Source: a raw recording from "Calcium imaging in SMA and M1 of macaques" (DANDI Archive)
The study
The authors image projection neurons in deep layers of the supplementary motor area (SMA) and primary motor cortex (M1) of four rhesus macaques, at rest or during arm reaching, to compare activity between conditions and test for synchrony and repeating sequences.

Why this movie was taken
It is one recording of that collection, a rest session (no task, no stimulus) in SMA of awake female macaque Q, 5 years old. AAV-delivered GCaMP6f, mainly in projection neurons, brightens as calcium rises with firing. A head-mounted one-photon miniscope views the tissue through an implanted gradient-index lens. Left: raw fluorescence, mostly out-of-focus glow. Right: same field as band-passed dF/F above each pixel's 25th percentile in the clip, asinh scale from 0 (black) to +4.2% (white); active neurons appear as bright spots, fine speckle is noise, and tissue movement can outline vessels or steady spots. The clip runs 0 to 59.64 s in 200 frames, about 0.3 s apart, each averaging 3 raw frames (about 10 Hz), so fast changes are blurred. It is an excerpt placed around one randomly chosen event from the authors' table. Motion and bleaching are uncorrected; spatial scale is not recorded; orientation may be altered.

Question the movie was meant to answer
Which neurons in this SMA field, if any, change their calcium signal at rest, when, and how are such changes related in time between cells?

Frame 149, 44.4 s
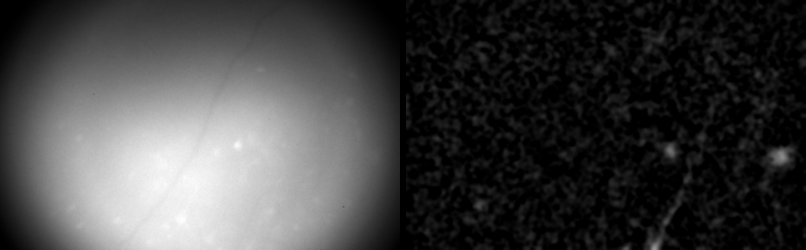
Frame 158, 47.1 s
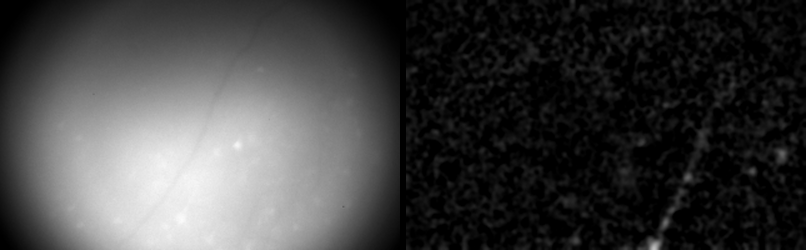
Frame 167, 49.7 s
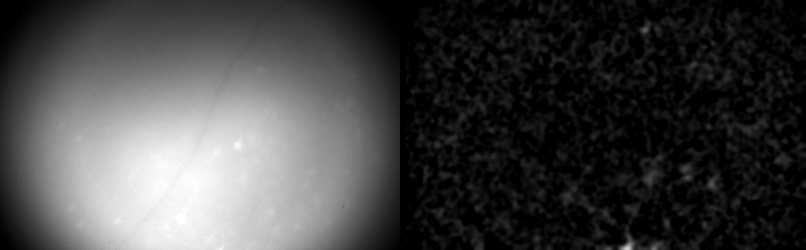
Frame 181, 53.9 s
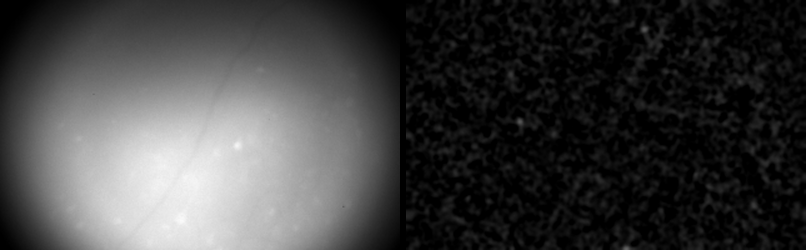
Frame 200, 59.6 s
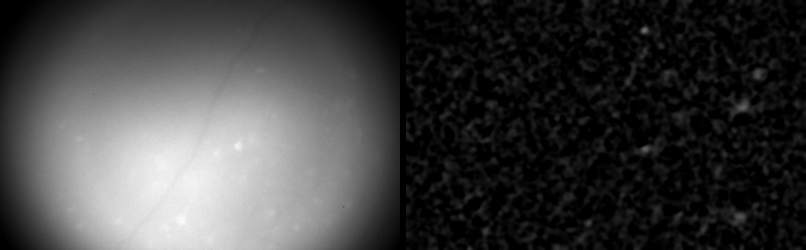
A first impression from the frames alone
Two near-parallel dendritic lines light together, twice, as if two apical dendrites of one bundle are co-active. Seen: at 50.9 s the dendrite resolves in its lower half into two parallel lines that merge farther from the edge, and the notes describe two lines again near 57 s. The edge soma is bright in the first episode and dim in the second. Established: apical dendrites of deep pyramidal neurons run in bundles. Inference: this may be two bundled neurons firing together, one neuron with an early-dividing apical trunk, or one blurred dendrite doubled by movement or band-passing. Co-firing within a bundle would be local synchrony that soma-based analysis would miss because the somata lie outside the field.

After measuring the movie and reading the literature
Two paired dendrite lines light together twice
In one minute of recording from a resting monkey's brain, two thin parallel nerve-cell branches lit up together both times either was active; they draw closer towards the picture's edge, which slightly favours one neuron with a forked dendrite over two neighbouring neurons firing together, but the fork was not seen and the movie cannot decide.

What this clip cannot show comes first: the shared base of the two lines lies outside the frame if it exists, there are only two events, and three raw frames are averaged into each 0.3 s picture. One neuron and two synchronous neurons are therefore not separated.

The doublet itself is real. In 2 of 2 episodes (frames 169-172 and 189-193) the unfiltered fluorescence shows two narrow ridges about 7.5 px apart. Two Gaussians explain 98% of the cross-profile, one about 71%. The valley exceeds every quiet window and the pattern repeats at r = 0.78. Drift is at most 0.35 px, no vessel lies between the ridges, and two other dendrites measured the same way are single.

The lines do not visibly rejoin away from the edge. They converge towards it, from 7.6-8.8 px at 24-40 px in to about 4.5 px at the last rows, where the left is about twice as bright. This is the main argument for one early-dividing apical dendrite. It is imperfect: the separation wavers further out, the extrapolated origin ranges from 4 to 18 px beyond the edge, and the right ridge does not brighten towards the base.

The bright edge soma is a different cell. Its dendrite lies to the left and lights in four earlier episodes with the pair dark; it is active in the first episode and below threshold in the second. That explains the changing soma brightness.

Timing helps less than it first seemed. The lines correlate at the noise ceiling (0.92), and neither has an episode of its own above about 0.25% dF/F. But a third thin line 25 px away, with no visible link to the trunk, is active in the same 2 of 2 episodes with the same scaling and ceiling-level correlation. It may be another branch or another neuron, so co-timing does not identify a shared cell. The left line also outlasts the right by two frames in both episodes, its centroid later by 0.6 and 1.2 frames, which counts mildly against identical sources.

I hold one forked neuron at about 55% and bundled co-active neurons at about 38%. In mouse, sibling branches of one layer 5 neuron correlate at 0.92 (PMC6974354), and early-dividing apical dendrites are described in rodents (PMC4481152), so the favoured reading is a new example of a known kind. In the passages read, the source reports synchrony between somata only and says dendritic profiles were rejected. None of 3 other movies shows this field. The full session at 10 Hz would be the test: one line lighting alone would refute the single-neuron reading.

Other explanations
1. Two (or three) bundled dendrites of different co-active neurons, about 38%. For: separate at the edge, later left decay in 2 of 2 episodes, third line co-active in 2 of 2. Against: proximal convergence; no lone episode; two other nearby dendrites (the edge soma's and the one at 148-160) follow different time courses, so not every nearby dendrite is co-active.
2. One dendrite doubled by movement, filtering or display, under 2%. Against: unfiltered ridges, sub-pixel drift, two single-ridge controls.
3. Vessel shadow splitting one broad dendrite, about 2%. Against: no matching dark line, narrow ridges.
4. The recurring edge soma owns one or both lines, about 3%. Against: its dendrite is about 8 px left of the left line and lights without the pair in four earlier episodes. For: it is also active in E1, so some spill into the left ridge there is possible despite the joint fit.

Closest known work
PMC6974354 (opened), nearest: mouse V1 layer 5, sibling tuft branches of one neuron correlate at r = 0.92 while a branch of another neuron is distinct. Same: branches co-light. Differs: mouse, two-photon, tuft, reconstructed neurons. Left as new: only one unreconstructed example in deep macaque SMA.
PMC4481152 (opened): review; early-bifurcating dual apical dendrites of layer 5 cells in rodent medial prefrontal cortex. Same proposed shape; no such calcium pair in the passages read.
PMC8211867 (opened): macaque motor cortex dendrites, two-photon; 187 of 4365 ROIs at rho of at least 0.8 taken as likely sharing a neuron with another ROI. Same logic, superficial dendrites.
PMC12192352 (opened): the source, soma-based synchrony.
PMC5469893 (not opened): theory on apical bundles.

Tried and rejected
- Motion, filter, vessel and edge-soma explanations, as above.
- Matched timing and amplitude as evidence for one neuron: rejected after a check, because the unconnected third line matches equally well.
- Unsmoothed 4 SD thresholds: inflated by the edge-soma dendrite's own events; replaced by a robust SD. Results with three baseline choices are similar.
- First bright-neuron control was misaligned and crashed; redone.
- Could the data handling produce it? Not the two ridges (present before band-pass, static field). But averaging 3 raw frames to 0.3 s can make distinct onsets look simultaneous, projection can bring dendrites at different depths together, and a 60 s excerpt with two events can hide lone lighting.

